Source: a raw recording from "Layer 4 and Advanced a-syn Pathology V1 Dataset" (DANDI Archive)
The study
Alpha-synuclein preformed fibrils, which seed Lewy-like aggregates, were injected into mouse primary visual cortex (V1). Neuronal calcium was then imaged in vivo, in layer 4 at 3-6 months and in other mice at an advanced stage of pathology.

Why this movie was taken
It is one of many runs collected to follow V1 activity after injection, and was not chosen for its content. It shows live Scnn1a-Cre:GCaMP8s mouse 1159 at 6 months, in a spontaneous run with no stimulus described. The file does not say whether this mouse got fibrils or was a control. GCaMP8s, mainly in layer 4 excitatory neurons, brightens when they fire; it does not label aggregates. Left: two-photon fluorescence, fixed contrast. Right: same field, dF/F against each pixel's 30th percentile in this clip, black 0% to white +76%; fine speckle is noise, embossed edges are motion. Steadily bright cells can therefore look dark on the right. Raw imaging was 10 Hz; four frames are averaged into each 0.4 s frame, blurring fast events. The clip covers 0-59.6 s, raw frames 440-1039 of 3000, rigidly aligned and smoothed. Bleaching is uncorrected. Scale is unrecorded; the view may be rotated or mirrored.

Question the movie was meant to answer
What spontaneous activity, if any, do the labelled V1 neurons show, and how is it distributed over cells and time?

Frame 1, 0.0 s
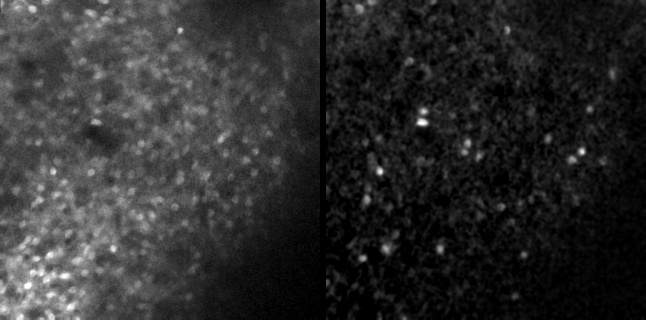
This is a sheet of excitatory neurons in the primary visual cortex of a living mouse, mainly layer 4 cells that express GCaMP8s through Scnn1a-Cre. In other work, these cells receive visual thalamic input, excite one another and pass activity on to layer 2/3, while local interneurons keep their firing sparse. When a neuron spikes, calcium enters through voltage-gated channels, binds GCaMP8s and brightens the soma, then is pumped out over a few hundred milliseconds or more. With no stimulus described, the run asks what the circuit does on its own. Fibril-seeded synuclein could alter that by disturbing synapses or excitability, but this mouse's treatment is unknown and aggregates are unlabelled.

The network is in a sparsely active state: of the hundreds of labelled somata, roughly twenty stand above their own baseline, scattered singly or in twos and threes among quiet neighbours. The strongest response comes from a cell bordering a dark gap, probably a blood vessel, with a second active cell beside it. The densely packed, brightest somata are mostly silent in dF/F, so their brightness probably reflects expression, resting calcium or better optical access. One frame cannot show whether the active cells have just fired or are decaying from earlier spikes.

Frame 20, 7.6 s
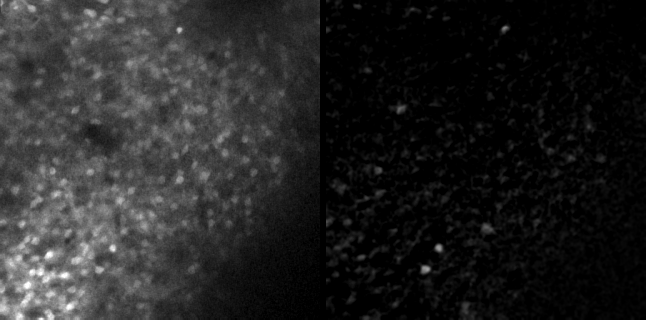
The network stays sparse, but its active members turn over within seconds, with no spread from cell to cell. The neuron bordering the dark gap has almost returned to baseline by 1.2 s, so its calcium was cleared quickly once firing slowed or stopped. Other cells keep their calcium elevated for longer than a single spike would explain. One in the densely packed region climbs to a peak around 2.4-4.0 s and fades by 6.4 s, while another nearby dips, rises again by 4.0 s and is still elevated at 7.6 s. These probably fired repeated spikes or bursts. A neighbour joins the second cell at 6.4 s, but one such pairing does not show a connection.

The diffuse signal between somata swells to about 5% above its usual level at 5.2 s, then falls to about 9% below it by 6.4 s. The contrast of the resting somata changes much less, which points to axons and dendrites of the neuropil gaining and losing shared synaptic input rather than to dimmer imaging. Neuropil also fills cell-poor tissue, and in other work in V1 it fluctuates coherently over at least 200 µm (PMC5519560), so the breadth of the drop is expected. The tissue shifts by only a fraction of a soma's width, although a small focus change cannot be ruled out.

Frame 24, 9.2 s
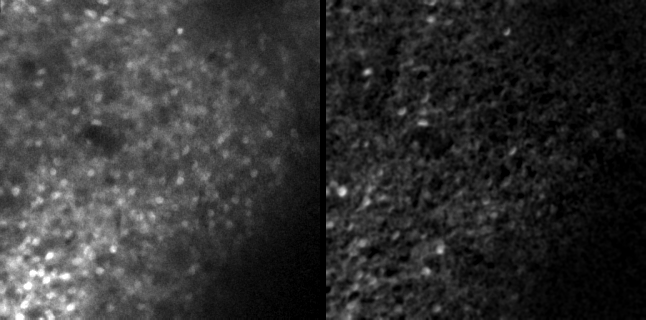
Firing passes to a different set of neurons while the earlier pair winds down. The two cells in the densely labelled region are dimmer after 7.6 s but still visible at 9.2 s, so calcium is probably being cleared faster than their falling spike rate replaces it. Meanwhile a soma well away from them, at the edge of the field, rises from faint at 8.4 s to one of the strongest responses at 9.2 s, and a second, distant cell climbs over the same period. Growth across several frames suggests repeated spikes, and the separation suggests independent recruitment or shared input rather than local spread.

From 8.8 s the signal between somata also lifts, first in the densely labelled region and then across most labelled tissue. It starts while the tissue is still, and the contrast of resting somata rises only about half as much, so a shared rise in neuropil activity is the likelier source. The brain does shift by about a sixth of a soma's width at 9.2 s, which embosses cell edges. The flattened spot on the rim of the dark gap is therefore not secure evidence that the neuron there fired again.

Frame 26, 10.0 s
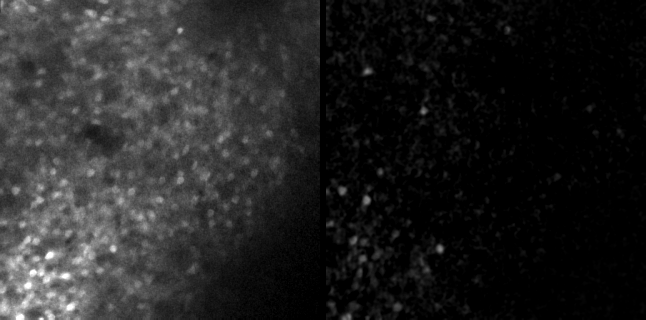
Activity changes hands between two nearby neurons while the tissue-wide rise subsides. The soma at the field edge holds its response against its surroundings through 9.6 s, then dims by 10.0 s, as expected if its firing slowed and calcium is being cleared. Its neighbour, smeared at 9.2 s, becomes a compact soma and stays bright, so it matches or exceeds the first cell by 10.0 s. Their overlap fits shared input or coincidence as well as a connection. In the densely labelled region, one of the earlier pair nearly fades out while the other persists, so they are not locked together, and several modestly active somata remain.

The signal between somata retreats by region: at 9.6 s it has gone from the sparsely labelled side but lingers in and around the dense region, and by 10.0 s it is low almost everywhere. A dimming of the illumination would reach all tissue together, so a fading volley of neuropil input fits better, with a slight tilt or focus recovery possible as the embossing disappears. The flattened spot on the gap's rim vanishes too, so it was probably motion; a small spot slightly away from the rim persists and may be a different active cell.

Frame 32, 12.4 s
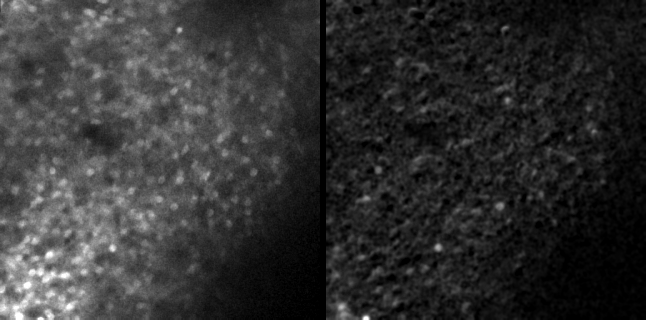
Two neighbouring neurons at the field edge wind down in sequence, while a third, farther away, holds its calcium high. The outermost cell dims at 10.8 s and is lost by 11.2 s; its partner stays compact through 11.6 s, then drops close to background at 12.0 s. Their staggered decline suggests separate spike trains, even if a shared input first recruited them. The third soma, on the margin of the densely labelled region, remains bright from 10.0 to 12.4 s. Steady calcium extrusion should have dimmed it, so repeated spiking probably keeps replenishing its calcium.

A new neuron switches on within one frame at 12.0 s and persists at 12.4 s, consistent with a brief burst. It is separated from the other active cells by quiet somata, so recruitment remains scattered.

The diffuse lift begins at 12.0 s on the sparsely labelled side and covers the field by 12.4 s. This regional start, and a rise larger than that of the resting somata, favour shared neuropil input. The tissue moves less than a twentieth of a soma's width between these frames, although it sits slightly off its usual position and cell edges emboss. The flattened spot near the fading partner and the bright one cut by the border are therefore not secure firing.

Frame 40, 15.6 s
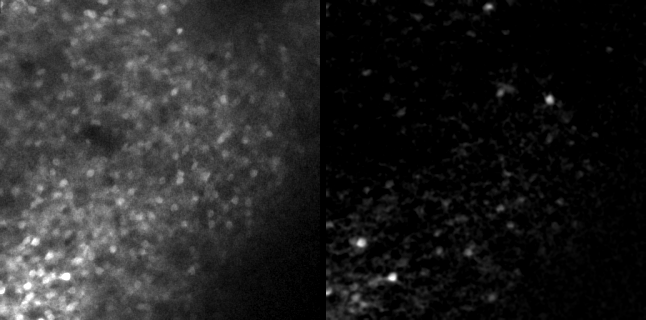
The active set turns over again, with firing shifting partly into the densely labelled region. The soma on its margin, bright since 10.0 s, holds through 12.8 s but is weak by 13.6 s, so the spiking that replenished its calcium probably slowed or stopped. A distant neuron is bright at 13.6 s, then dims over about two seconds as calcium is extruded faster than spikes restore it.

Within the dense region, one soma climbs from 13.6 s to a strong response at 15.2-15.6 s, suggesting repeated spikes. Two touching somata brighten together by 14.4 s, then diverge: one fades while the other stays high. Shared input may have recruited both, but their spike trains then differed; optical overlap could also exaggerate the pairing. Elsewhere, two widely separated neurons appear between 14.4 and 15.2 s, and one is already dimming at 15.6 s.

The diffuse signal falls by 13.6 s, rises toward 15.2 s and collapses by 15.6 s. The brightest somata outlast that collapse, so their responses are more secure than the background swell.

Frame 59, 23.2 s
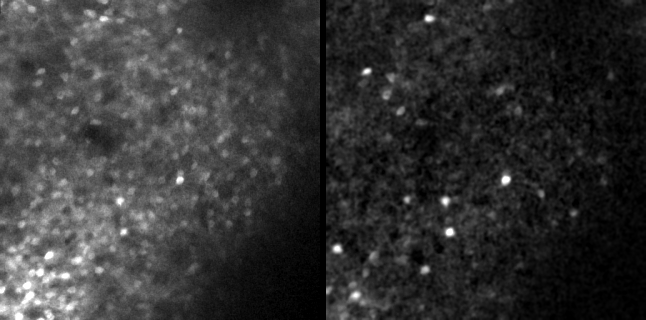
The network moves from a quiet handover into its busiest moment since the start, with several separate neurons holding high calcium together by 23.2 s. The two strong cells in the dense region and the distant one beyond it dim from 15.6 s over several seconds. That is slow for calcium extrusion alone, so their spiking probably tapered rather than stopped abruptly. Deep in the dense region one soma peaks at 18.0 s and fades soon after, while a neighbour active since about 14 s stays raised.

Mid-field, activity passes between two touching neurons. The first peaks at 18.4 s; its partner jumps at 19.2 s, sags to under half by 21.2 s and recovers by 22.0 s. The sag remains when measured against nearby tissue, so it suggests two firing bouts rather than a background dip. New somata then join in steps: one near the dense margin by 21.6-22.0 s, followed by its neighbour and a distant cell by 23.2 s, while a cell at the field edge, already active at 19.2 s, climbs further. Staggered onsets with quiet cells between them favour loosely shared input or a change in cortical state over local spread, but chance overlap remains possible.

The diffuse lift at 23.2 s comes with almost no tissue movement and with somata at their sharpest, so shared neuropil input is the likelier source.

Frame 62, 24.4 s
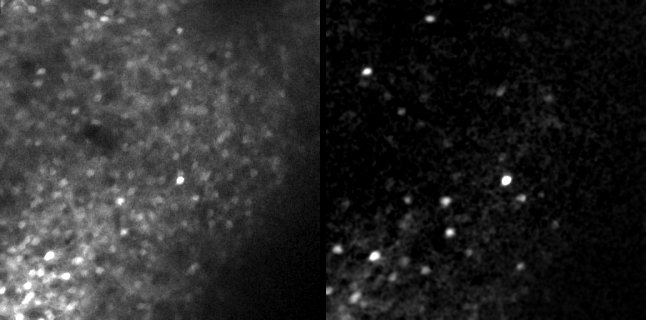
The busy moment breaks up cell by cell rather than ending as a shared event. The mid-field neuron stays strong through 24.4 s, as does a distant one at the edge of the field beyond the dark gap, so both are probably still spiking often enough to offset calcium extrusion. The two cells near the dense margin dim modestly from 23.6 s, while a weak group near the distant neuron fades toward background, consistent with slower or halted firing.

Recruitment continues meanwhile. A soma in the dense region climbs from faint at 23.2 s to strong by 24.0 s and holds, suggesting a burst or repeated spikes. A weaker cell close to the mid-field neuron appears at 24.0 s and persists, as does an isolated one from 23.6 s. Their scatter again gives no sign of a spreading wave.

The diffuse signal drains over about a second, almost completely in the moderately labelled tissue around and beyond the gap, while about half of it remains in the dense region. Tissue position hardly changes and somata stay sharp. Neuropil input that declines first in one part of the field explains this better than a focus shift, though the falling background may still exaggerate the fading of weak cells there.

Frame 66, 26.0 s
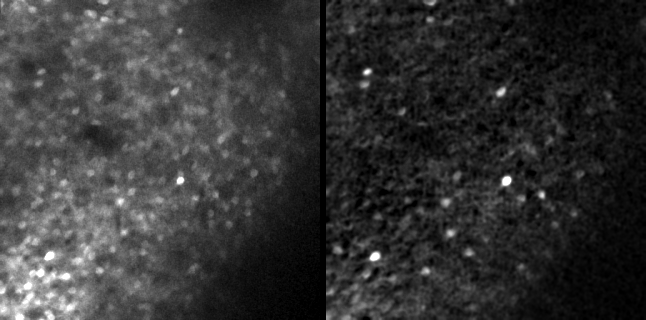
Three neurons keep firing while a slow recruit replaces cells that are winding down. The mid-field neuron, the strong soma in the dense region and the distant one at the field edge beyond the gap stay bright to 26.0 s, so repeated spikes are probably still replenishing their calcium. A cell well away from them climbs through the interval, from faint at 24.4 s to strong at 26.0 s. A build-up this gradual fits accumulating spikes better than a single burst, and because it starts before the background lifts, motion does not explain it. The two cells near the dense margin weaken by 25.2 s, and a group deeper in the dense region fades, as expected if spiking slowed.

The diffuse signal lifts at 25.6 s, about three times more in the dense region and beside it than in the tissue farthest beyond the gap, while the brain is still and the somata remain sharp. That favours regional neuropil input. One frame later the lift covers the field and the tissue shifts by under a tenth of a soma's width, enough to emboss cell edges. Arousal could drive both the input and the movement, but behaviour is not shown. Small somata that emerge during this lift, including one beyond the mid-field neuron, are less secure.

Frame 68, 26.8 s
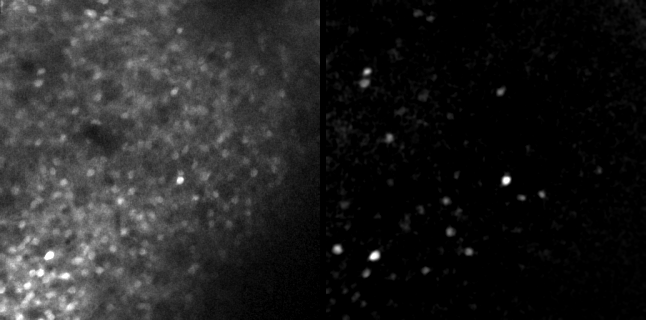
Recruitment continues as the tissue-wide lift collapses, so cell firing and the background are not rising and falling together. A soma at the outer edge of the dense region goes from faint at 26.0 s to clear by 26.4 s and holds, while another, a short way from the dark gap, emerges at 26.4 s and strengthens by 26.8 s. Both brighten against a falling background, so new spiking is the likely cause.

The mid-field neuron and the strong dense-region soma stay high, probably through continued spikes. The distant neuron at the field edge beyond the gap dims over two frames, consistent with slower firing and calcium extrusion, although the background loss exaggerates its drop. The two small cells beyond the mid-field neuron weaken but remain compact after the embossing clears, so motion alone did not create them.

The diffuse signal swings from about 8% above its usual level to 6% below within 0.8 s. The tissue moves by under a tenth of a soma's width and the somata do not come back into sharper focus as it falls. A shared neuropil volley that ends is therefore the better account; cell-poor tissue dims too because axons and dendrites fill it.

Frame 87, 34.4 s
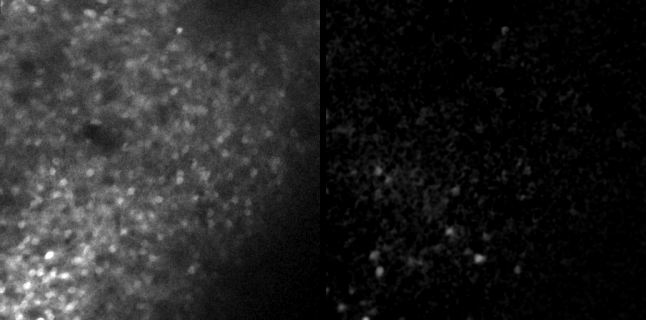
The network falls from its busy spell into another quiet stretch, as sparse as those near 7 and 11 s, with long-active neurons winding down over different times. The cell near the dark gap, newly recruited at 26.8 s, peaks by 28.0 s and is lost by 32.0 s, like a burst followed by tapering spikes and calcium extrusion. The mid-field neuron fades from 29.2 s and is nearly gone by 33.2 s; the strong dense-region soma dims more slowly and is still weakly visible at 34.4 s.

One small cell beyond the mid-field neuron more than doubles its response at 27.2 s, while that neuron is still strong, and outlasts it, remaining visible at 32.0 s. This shows real firing, though the overlap does not show a connection.

Between 31.2 and 32.4 s a diffuse patch with faint strands brightens between active somata in the dense region. It is too spread out for one soma, so it is probably dendrites or axons, or an active cell just out of focus.

Background dimming does not explain the quiet, because somata weaken while the diffuse signal partly recovers at 31.6-32.0 s and again at 33.2 s. Reduced drive or a cortical state change is plausible. Weak recruitment continues at 34.4 s, including a soma just beside the margin cell that had been active until 32.0 s.

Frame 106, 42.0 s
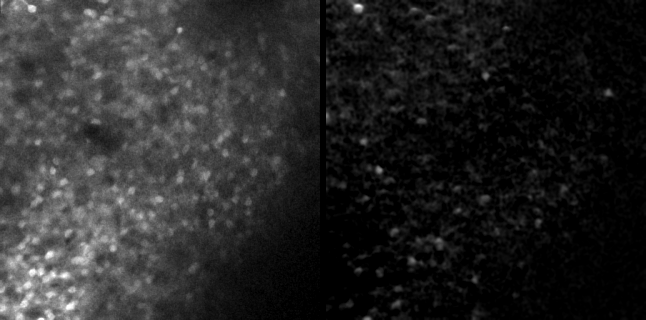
The network partly revives as firing shifts out of the dense region into the moderately labelled tissue around the dark gap. The strong dense-region somata at 34.4 s fade by 36.8 s, while two small pairs of neurons near the gap brighten by 35.6 s and recur or persist through 40.8 s. Within the pair nearer the dense region, one cell leads at first, then its partner, already faint at 34.4 s, takes over and peaks near 40.8 s. Shared input could recruit both, but their spike trains differ.

Beyond the gap, a lone soma rises from 36.8 s, stays near its peak from 37.6 to 38.8 s and fades over about three seconds, probably a burst with tapering spikes. It stays bright at 39.6 s while the background falls to its lowest level so far, about 11% down at 39.2 s, with almost no tissue movement. A lull in neuropil input would do this, but resting somata dim by most of the same amount, so a small focus or brightness dip may contribute. By 42.0 s few cells are active; a neuron at the field corner fires most strongly, with a thin process, perhaps a dendrite, visible beside it. Embossing makes weaker dense-region spots there insecure.

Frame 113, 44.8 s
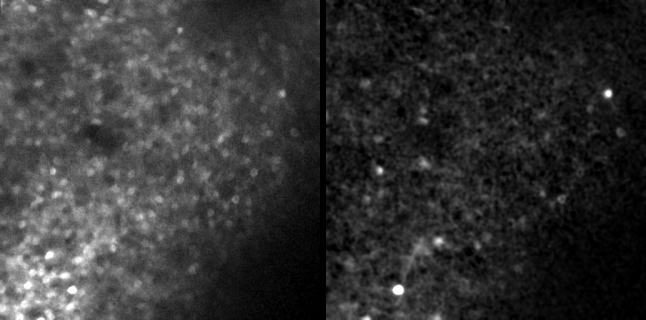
One neuron deep in the dense region fires its strongest burst so far, and its calcium signal extends beyond the soma. The cell emerges at 43.2 s, holds at 44.0 s, then jumps to saturation by 44.4 s and stays there, so its spiking probably intensified. As it does, a process becomes visible, widening toward a diffuse patch beside another active soma. This is probably a dendrite leaving the focal plane, with calcium entering as spikes back-propagate. The patch brightens by 44.0 s, before the process is clear, so it could instead be an out-of-focus cell or local neuropil; the alignment shows no synapse.

A far-off neuron on the sparsely labelled side also ramps from 44.0 s to a strong response, hinting at shared drive or coincidence. The corner neuron fades after 42.0 s, while one cell near the gap fluctuates but persists.

Embossing subsides by 44.4 s, so these responses are not motion. The diffuse lift at 44.8 s comes with little tissue movement and rises about twice as much as the contrast of resting somata, which favours shared neuropil input over focus drift.

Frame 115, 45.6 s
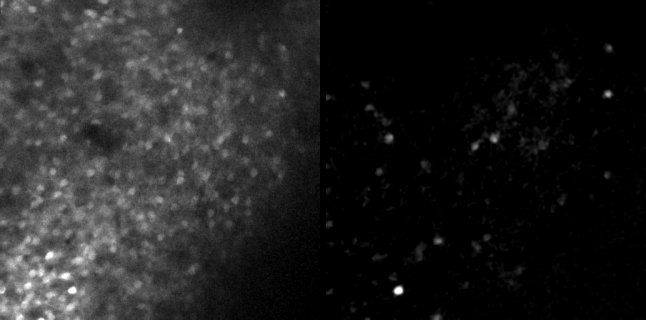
The deep dense-region neuron keeps its soma saturated while its process disappears. The process is gone by 45.2 s, and only a weak remnant of the patch beside the neighbouring soma lasts to 45.6 s. A thin dendrite clears calcium quickly because of its high surface-to-volume ratio. The contrast of surrounding somata is unchanged between 44.8 and 45.2 s, so a focus shift is the less likely reason for the loss, though clipping masks any fall in the soma.

New cells join as others decline. Two neighbouring mid-field somata emerge at 45.2 s and strengthen by 45.6 s, as does a cell beside the dark gap. All three brighten against a falling background, so new spiking is likely. The far-off neuron dims modestly while another emerges nearby at the field edge.

The diffuse signal falls almost everywhere by 45.6 s but unevenly, leaving a faint patch between the mid-field pair and the sparsely labelled side. This unevenness favours a widespread drop in neuropil input with local activity continuing in the patch. Resting somata dim by part of the same amount, so a slight focus or brightness change may add to it and exaggerate the fading cells.

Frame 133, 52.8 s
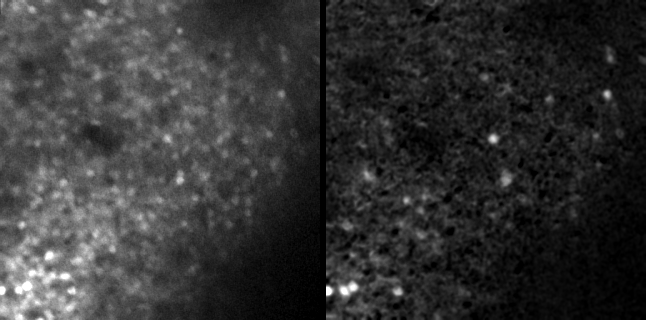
Firing concentrates in a few persistent neurons, then a tight cluster in the dense region takes over. The cell beside the dark gap and one of the mid-field pair grow far stronger by 48.0 s, confirming that their earlier brightening was real firing. The gap cell then fades by 52.8 s, whereas the mid-field cell and the far-off neuron stay bright, so repeated spikes are probably still replenishing their calcium. The saturated dense-region neuron is nearly lost by 48.0 s but visible again at 52.8 s, suggesting separate bouts. A cell at that region's outer edge peaks at 48.0 s and decays over several seconds.

Deeper in the dense region, one soma lights up at 48.0 s and stays active; two neighbours join by 51.6 s, and all are strong at 52.8 s. Local excitation or shared input could explain this staggered clustering.

The diffuse lift starts by 51.6 s near the dense margin and toward the sparsely labelled side, while tissue beyond the gap is still dark, and covers the field at 52.8 s. Regional neuropil input fits that onset. At 52.8 s, however, resting somata lose contrast and dark pits replace some cells as the tissue shifts, so defocus contributes then. The diffuse patch near the dense margin is not secure somatic firing.

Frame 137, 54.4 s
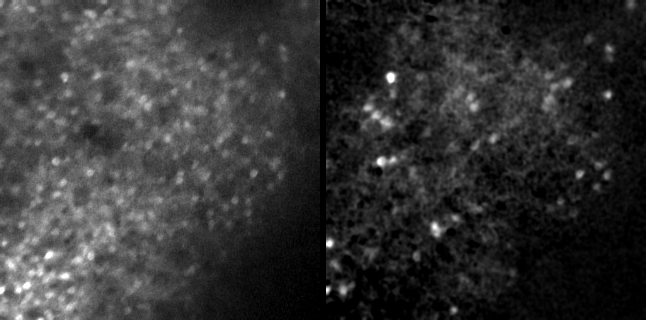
Firing is handed to a new, larger set of neurons around the dark gap during strong brain movement. The mid-field cell weakens from 53.6 s and the dense-region cluster loses its members in turn, so their spiking probably slowed. A neuron beyond the gap goes from faint at 53.6 s to saturated by 54.0 s, consistent with an intense burst. A pair beside the gap, first seen at 53.6 s, is smeared at 54.0 s and resolves into two compact somata by 54.4 s, when a row of neighbours and cells on the sparsely labelled side are also active.

Body movement and arousal raise V1 activity in other work, which could link this recruitment to the motion, but behaviour is not shown. Because the dense region darkens while other areas stay lifted after the embossing fades, a lingering focus or tilt shift may reveal some cells and hide others. The saturated neuron is the most secure response; the distant long-active cell persists but dims.

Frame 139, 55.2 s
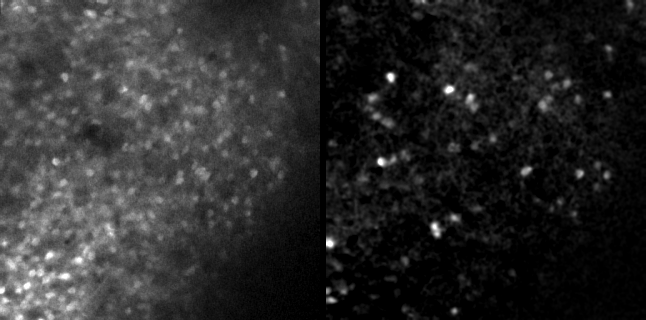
Two more neurons join the active set while the field-wide diffuse lift drains away. A soma between the gap region and the sparsely labelled side is not distinguishable at 54.4 s, emerges at 54.8 s and approaches saturation by 55.2 s. Another, well away toward the sparse side, appears at 54.8 s and stays bright. Both hold or gain against a falling background, so new spiking is likely, probably a short burst building calcium over several hundred milliseconds.

The neuron beyond the gap and the stronger member of the gap pair remain high, consistent with continued spikes or slow calcium decay after an intense burst, while the weaker partner and most of the nearby row dim. That row's cells look less certain, because their fading tracks the background. Focus recovery is unlikely to explain it: the resting somata do not regain the contrast they lost during the movement. Falling neuropil input, together with slower firing in the row, fits better. The persistence of the bright, compact somata shows that movement alone did not create those responses, although arousal could still have helped recruit them.

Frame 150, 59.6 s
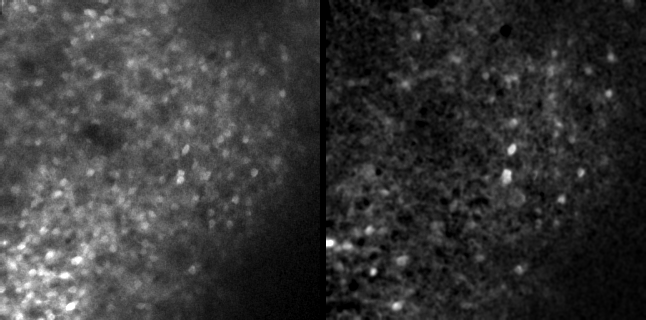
The set recruited around the dark gap stops firing, and a different one takes over. The neuron beyond the gap, the stronger gap-pair member and the two late recruits dim by 56.0 s and are faint or lost by 57.6 s. The background also collapses at first, but they keep fading as it lifts again at 57.6 s, so calcium extrusion after slowed spiking probably explains the loss.

A soma deep in the dense region is strong by 57.6 s, peaks near 58.0 s and wanes by 59.6 s, consistent with a burst. Mid-field, what look like two touching somata emerge at 58.0 s and strengthen, and a neighbour joins strongly at 59.6 s. They brighten even as the background falls at 58.8 s, so spiking is likely; shared input or local excitation could explain the grouping.

The diffuse lift at 59.6 s, about 9% and strongest toward the sparsely labelled side, comes with almost no sideways movement, so neuropil input is plausible. The imaging plane is also drifting: a steadily bright soma loses half its contrast between 55.2 and 59.6 s and becomes a dark pit. Apart from the broad recruitment around the brain movement, firing stays sparse across the minute and changes hands without a visible travelling wave; nothing here reveals whether synuclein shapes it.

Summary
Layer 4 excitatory neurons combine thalamic and local input. When they spike, calcium enters and GCaMP8s brightens until the calcium is extruded. In this movie a sparse set of somata was active at most moments, and its membership changed within seconds. Activity was scattered at 0 s, then passed among cells at the field edge and in the dense region through 15.6 s. In a busy spell at 23-28 s about ten neurons at a time held high calcium together, probably through repeated spikes. Those cells wound down at different times into a quiet stretch around 33-34 s. Firing then moved toward the dark gap, a dense-region neuron fired intensely from 44.4 s and briefly showed a calcium-filled process, and a local cluster was active by 52.8 s. The largest set, up to about twenty somata around and beyond the gap, lit up at 54.0-55.2 s during brain movement, faded by 57.6 s, and gave way to mid-field cells by 59.6 s. The diffuse signal between somata rose and fell by 5-10% throughout, probably mostly from shared neuropil input; movement and focus change add to it from 52.8 s.

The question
The movie answers partly. The labelled neurons are clearly active without a described stimulus: compact somata brighten and fade independently, most securely at 26.8 and 45.6 s, when the background is low. Activity is sparse, spread across the field and staggered, with occasional small groups (52.8, 54.4 and 59.6 s) and no visible travelling wave. It varies over time, from the busy spell at 23-28 s and the peak at 54-55 s to quiet stretches near 7, 11, 34 and 42 s. Somata are mostly not synchronous. The neuropil probably is: its lifts often start in one region, involve little tissue movement before 52 s, and exceed the change in resting somata. How many cells the 54 s event really recruited stays uncertain, because the brain moved and the imaging plane changed. Spike counts, rates and any effect of synuclein cannot be read from this clip.

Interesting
1. Some neurons seem to fire in repeated bouts. A cell near the gap is active at 26.8 and 45.6 s, and a far-off cell at 45.6 and 59.6 s. The mid-field site active at 26.8 s is active again at 59.6 s, but two touching cells share it and both take part. A highly excitable or strongly driven subset is possible. Confidence is moderate; track cells across all 3000 frames and compare recurrence with shuffled activity.

2. Several somata hold high calcium for many seconds, as the mid-field neuron does from 22.0 to about 29 s. Repeated spiking is likely, but altered calcium clearance or buffering is possible. Confidence is high for the duration and low for the cause; targeted electrophysiology with simultaneous imaging would separate them.

3. Diffuse lifts last about a second and often begin in part of the field before spreading (12.0, 25.6, 51.6 s). In other work neuropil signals are coherent across V1 (PMC5519560) and follow the local field potential (PMC9950142), so these may report shared synaptic input or arousal. Two other spontaneous runs, one from this mouse, show similar swings with smaller shifts. Confidence is moderate; add a field-potential electrode, pupil and running records, and a calcium-independent reference fluorophore.

